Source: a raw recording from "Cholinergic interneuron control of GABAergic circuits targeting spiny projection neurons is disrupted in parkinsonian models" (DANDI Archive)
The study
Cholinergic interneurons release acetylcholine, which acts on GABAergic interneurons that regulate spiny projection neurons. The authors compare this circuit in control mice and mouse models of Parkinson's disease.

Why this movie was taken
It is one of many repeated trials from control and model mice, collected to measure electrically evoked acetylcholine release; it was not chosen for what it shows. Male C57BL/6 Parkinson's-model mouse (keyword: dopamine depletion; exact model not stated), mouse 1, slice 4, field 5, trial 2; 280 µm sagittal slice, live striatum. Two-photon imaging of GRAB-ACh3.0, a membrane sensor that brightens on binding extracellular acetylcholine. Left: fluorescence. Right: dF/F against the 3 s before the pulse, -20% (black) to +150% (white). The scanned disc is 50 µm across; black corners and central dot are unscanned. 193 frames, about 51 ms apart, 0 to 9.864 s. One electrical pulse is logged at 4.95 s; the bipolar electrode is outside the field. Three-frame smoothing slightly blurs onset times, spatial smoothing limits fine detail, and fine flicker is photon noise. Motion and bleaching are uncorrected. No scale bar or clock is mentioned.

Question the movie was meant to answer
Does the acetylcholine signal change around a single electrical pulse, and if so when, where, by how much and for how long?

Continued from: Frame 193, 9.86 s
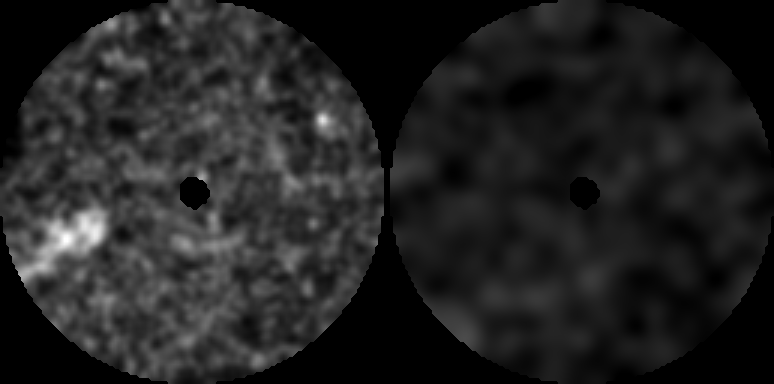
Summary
Cholinergic interneuron axons release acetylcholine into the striatal neuropil, where it acts on GABAergic interneurons and other targets until acetylcholinesterase and diffusion remove it. GRAB-ACh3.0 reports the extracellular transmitter, with its own binding and unbinding delays. The tissue was mostly quiet before the pulse, apart from one probable spontaneous release: a patch about 15 µm across rose some 30% at 1.95-2.00 s and faded with a time constant near 0.25 s, almost gone by 2.41 s.

After the pulse logged at 4.95 s, acetylcholine rose across most of the field, as if many varicosities released together. Smoothing and scan timing explain the first rise appearing at 4.88 s and at the centre. The sensor peaked around 5.03 s, averaging just under 50% over the disc, with roughly 55-75% in most of the half below the centre and 25-45% across much of the other half. Decline was widespread by 5.09 s, nearly complete by 5.60 s and finished by 6.58 s. The slice shifted by about 0.25 µm at the pulse and settled over the next 1-2 s, too little to produce the response. No second field-wide release followed, but a weaker local event near 9.7 s was probably spontaneous release.

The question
Yes: acetylcholine signal rises around the single pulse, and this movie shows it clearly for this field. The rise builds through 4.88, 4.93 and 4.98 s, peaks within about 100 ms of the pulse and decays with a time constant of about 210 ms. It covers most neuropil, strongest below the centre, but largely spares the elongated structure and small areas at the edges. Another trial of what looks like the same field gave nearly the same average peak, decay and map, so the response follows the pulse reproducibly. Exact onset is limited by smoothing and frame time. The early centre-first order also appears in a control mouse and in another model mouse, so it is a scan effect rather than a spread of release. These recordings have no trial without a pulse and cannot show any effect of dopamine depletion.

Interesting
1. The neuropil at 1.95 s, and more weakly near 9.7 s, probably received spontaneous release from one or a few axon branches. I am fairly confident of the first and moderately of the second, because both rose and decayed over several frames, beyond the flicker and without movement. The other trial here and two other fields showed nothing as clear. Unsmoothed data, many unstimulated trials and tetrodotoxin, which should abolish spike-driven events, would test this.

2. The half below the centre responded about 1.7 times as strongly, and the difference lasted through most of the decay and recurred in the other trial. Resting brightness is similar in the two halves, so a simple difference in sensor amount is less likely than denser release sites or more responsive sensor. I am confident of the difference, but not of its cause. Moving the electrode, saturating agonist to map sensor capacity and staining for cholinergic varicosities would separate these.

3. The evoked signal decayed near-exponentially, at a pace close to that of the smaller spontaneous event, so clearance was probably not saturated. My confidence is low to moderate, because sensor unbinding may set part of both decays. In other striatal slices, inhibiting acetylcholinesterase lengthened this sensor's decay after one pulse without changing its peak [PMC13449880], so hydrolysis probably matters here. Graded stimulation and measured sensor off-kinetics would test it.

